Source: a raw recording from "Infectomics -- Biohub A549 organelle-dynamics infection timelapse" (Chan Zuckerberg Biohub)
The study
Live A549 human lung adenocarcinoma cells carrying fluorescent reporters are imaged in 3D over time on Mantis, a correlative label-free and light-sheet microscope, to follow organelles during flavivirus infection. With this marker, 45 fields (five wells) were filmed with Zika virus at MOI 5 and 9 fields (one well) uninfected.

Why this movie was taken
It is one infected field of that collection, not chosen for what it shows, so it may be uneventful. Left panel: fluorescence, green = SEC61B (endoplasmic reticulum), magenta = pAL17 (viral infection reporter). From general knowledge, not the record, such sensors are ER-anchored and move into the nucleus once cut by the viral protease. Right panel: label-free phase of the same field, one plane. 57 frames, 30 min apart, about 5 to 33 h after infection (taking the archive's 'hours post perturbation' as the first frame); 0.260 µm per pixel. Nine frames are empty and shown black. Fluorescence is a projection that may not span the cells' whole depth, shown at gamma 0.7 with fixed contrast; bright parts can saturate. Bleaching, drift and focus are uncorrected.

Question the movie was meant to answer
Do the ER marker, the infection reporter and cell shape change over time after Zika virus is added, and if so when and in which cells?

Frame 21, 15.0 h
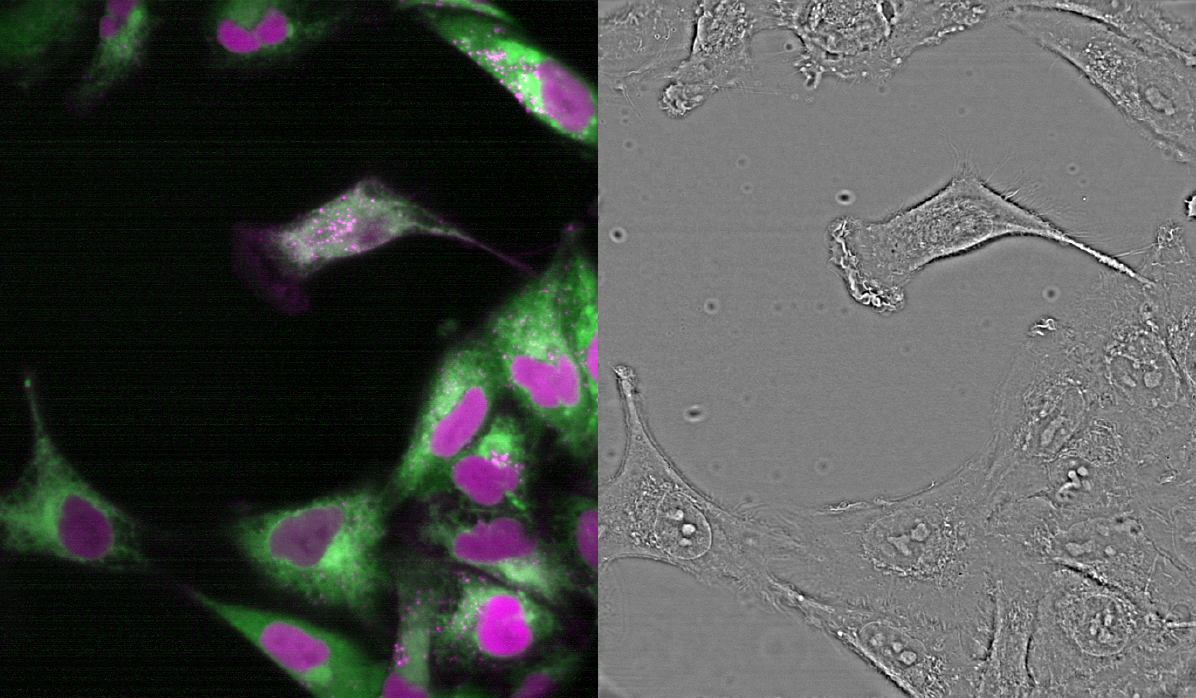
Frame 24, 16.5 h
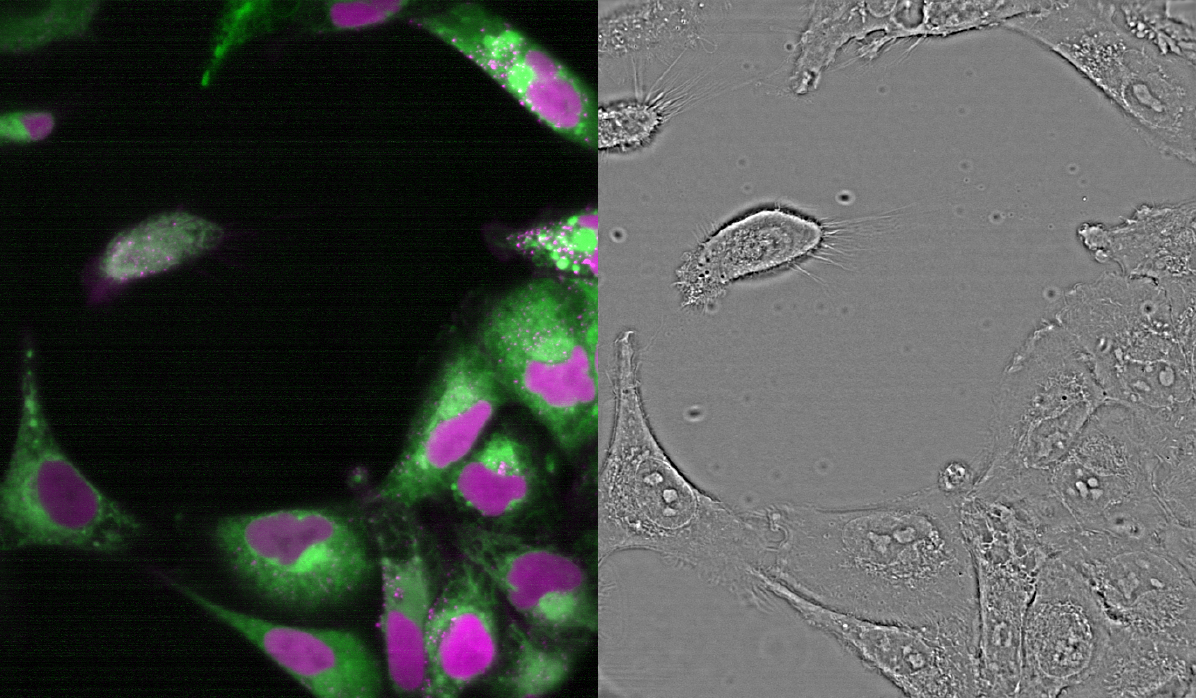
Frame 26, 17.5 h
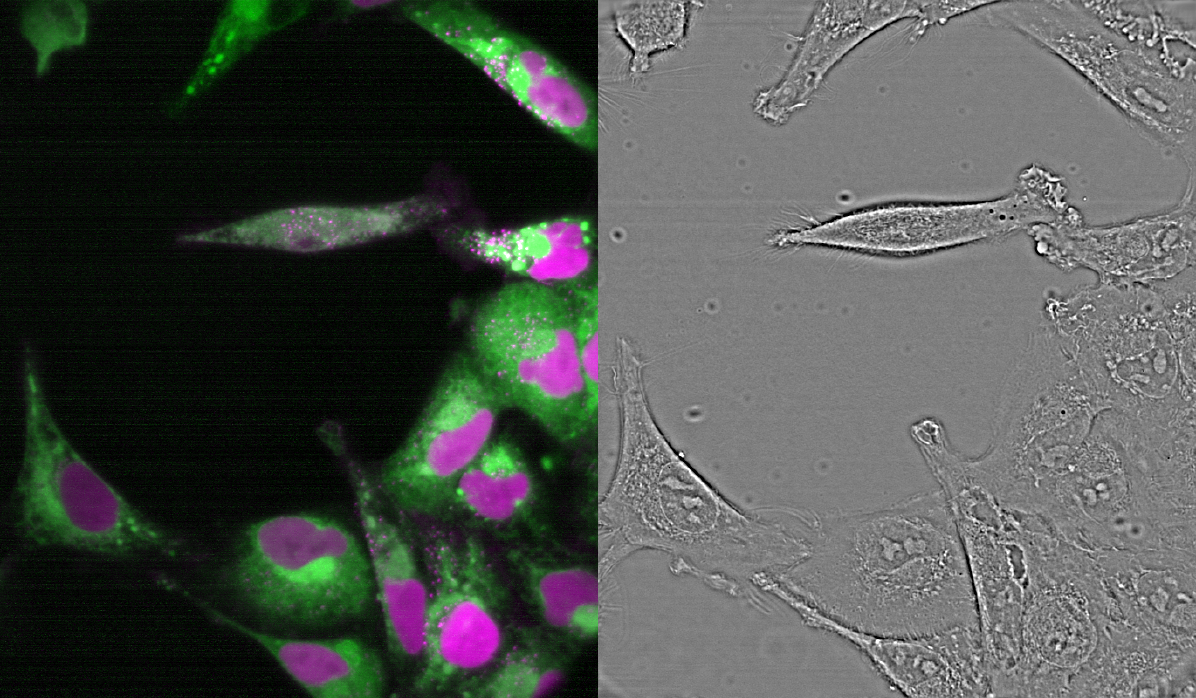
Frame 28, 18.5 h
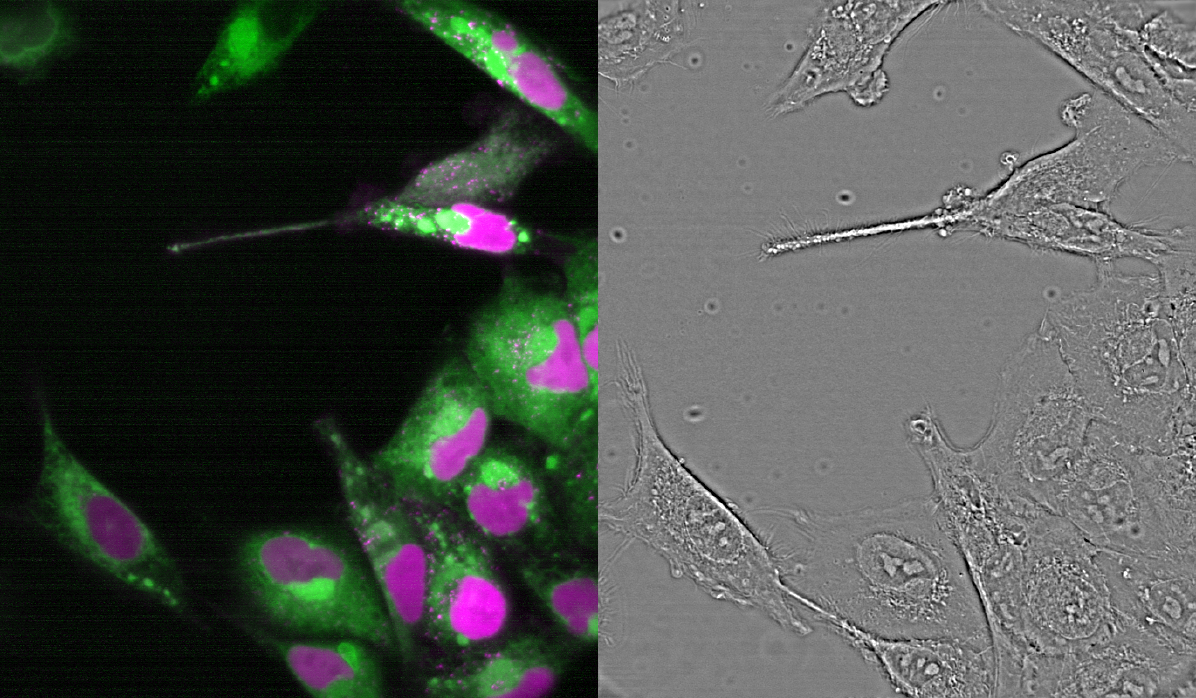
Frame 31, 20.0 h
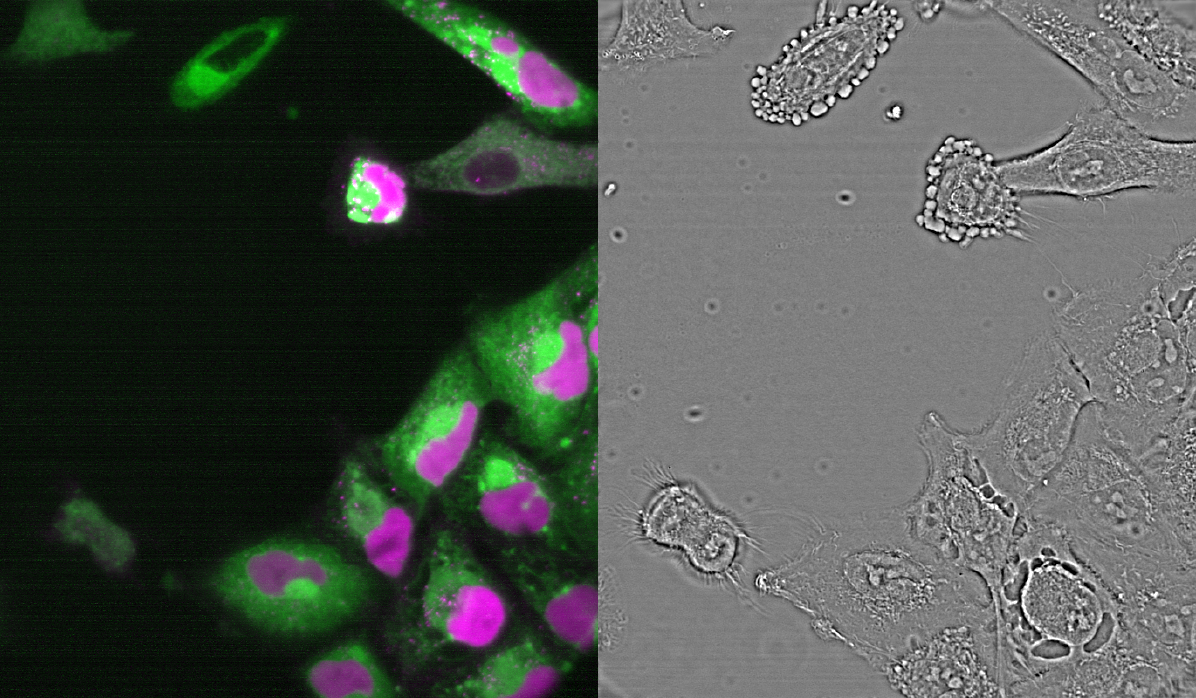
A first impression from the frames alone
Cells that keep a compact SEC61B mass survive, while lower-group cells that never form one or lose it die. Seen: three cluster cells hold compact masses to 33 h and live. In the lower group, the bright-nucleus cell shows no compact mass, the leader's pale juxtanuclear body fades before it rounds, and the weak-nucleus cell's crescent is gone by about 23 h. All three collapse between 26 and 27 h. Known from the work cited in the notes: one-sided clustering of Zika vesicles in A549 delays death pathways. Inference: retaining the mass, rather than reporter level, may mark tolerance. There are few cells, and one right-edge cell with curved SEC61B-rich ER dies at 33 h, so this is only a hypothesis.

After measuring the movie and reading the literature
ER clump goes with fewer deaths, not reliably
Among 71 lung cells in five films of Zika infection, those with a dense clump of endoplasmic reticulum beside the nucleus tended to die less often, but at least five died with the clump still there and at least three without one lived to the end, so it is a tendency and not a rule, and its cause is untested.

Two things the claim needs come first. Cause was not and cannot be tested here: nothing was perturbed and nothing stains the mass. And leaving out the field that suggested the idea, the landmark comparison is not significant (p=0.15). All 45 fields were not available; I used five infected fields and one control.

Zika virus gathers host ER into a dense body beside the nucleus. The first reader proposed that cells keeping this body live and those never forming or losing it die. In the original field the contrast is largely there: three of three cluster cells hold masses, three of three lower cells collapse at 26.0-27.0 h. One correction: the weak-nucleus cell did form a compact crescent before losing it.

Across 71 cells, 5 of 29 with a mass at 20 h died in view, against 10 of 23 without and 6 of 19 ambiguous. Many others left view. Following the mass automatically over time, it goes with a hazard ratio near 0.3, whether read 1, 3 or 4 h before death, and still 0.27-0.32 without the original field at the main threshold. Stricter thresholds, a half-hour lag, or eye-corrected states widen the interval past 1 without that field. Reporter level did not explain it.

The rule itself fails. Five of 21 deaths were in cells carrying the mass at or just before death, one inferred from debris; in one A4 cell the mass outlasts the cell by hours. One cell lost its masses and lived; two without a clear one lived. Three deaths did follow loss or fading.

The structure is known: perinuclear replication compartments in HeLa (PMC10754076), and in A549 an aggresome-like cluster whose prevention brings on CHOP early, though later many clustered cells have high CHOP too (PMC13288479). Most Zika-infected A549 cells die after reporter translocation (PMC5850402). What is left is the link between mass and fate in single live cells.

My reading, an inference, is that the mass marks a cell less likely to die soon, perhaps only because failing cells dim or never reach that stage. Projection, cell thinning and the local threshold could inflate contrast differences; they could not create the phase-visible deaths or the deaths with intact masses. With 21 deaths, partial blinding and about 20 correlated tests, I put the association at about even odds of holding. Blind scoring of all 45 fields, with mass as a time-varying covariate and reporter level included, would settle it.

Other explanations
(1) Protection: forming or keeping the mass delays death. For: fits HDAC6 knockdown work (PMC13288479) and HR about 0.3. Against: intact-mass deaths. Not testable here. About 20%. (2) Stage or health marker without protection: healthier or differently timed cells keep bright concentrated ER; sick cells dim. For: leader and #1 fade before death. Against a purely terminal change: effect at 3-4 h lag. About 40%. (3) Chance, informative loss of cells and scorer bias: only 21 deaths, 12 mass and 8 no-mass cells censored early, cells of one field not independent, non-significant landmark result without the discovery field. About 30%. (4) Projection/threshold artefact: about 10%. Projection and a median taken in a 42-pixel window (which can include neighbours) could change mass contrast when cells thin, round or touch; saturation caps the brightest. Linearising gamma and using ratios limits global bleaching. It cannot make the phase-visible deaths, nor the intact-ball deaths.

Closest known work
Nearest: PMC13288479 (opened passages). Same: A549 with Zika/West Nile form one-sided perinuclear clusters containing viral proteins and ER calnexin, called aggresome-like, and preventing them by HDAC6 knockdown brings CHOP on by 24 h. Differs: fixed cells and populations, no following of one cell to its death; it also reports ~50% of cells with high CHOP at 72 h although almost all have the cluster. PMC10754076 (opened): live ER in Zika-infected HeLa, clusters merge into 50-300 µm² perinuclear compartments, >80% of cells at 32 h; no match for death or survival. PMC5850402 (opened passages): live protease reporter in A549, >50% dead within 16 h of nuclear translocation; no ER mass in passages read. PMC9640912 (opened passages): live dengue reporter, perinuclear ER signal rises. Left as new: per-cell mass state against fate in live cells, with intact-mass deaths.

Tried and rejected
My first draft called the idea unsupported and put the association at about 0.2; the time-varying tests went against that, so it is raised. Automatic mass detection does not separate control from infected, checks of 23 eye-scored no-mass cells positive, misses visible masses in dying #65 and #21, and calls only 12 of 24 end survivors positive; some of those missed (#41, #49, #73) were scored as having a mass by eye at f31, so the eye correction, applied to deaths only, leans toward no effect. First tracker broke tracks; swapped tracks were cut or censored. B2 #31 looked like a mass-bearing death but the track swaps to a neighbour, so it is not counted. Reporter level: dead and surviving cells do not differ (0.278 vs 0.295, p=0.66). Blinding was partial: I had seen whole-field sheets first, and fates were read by the same person. About 20 correlated tests, no correction.

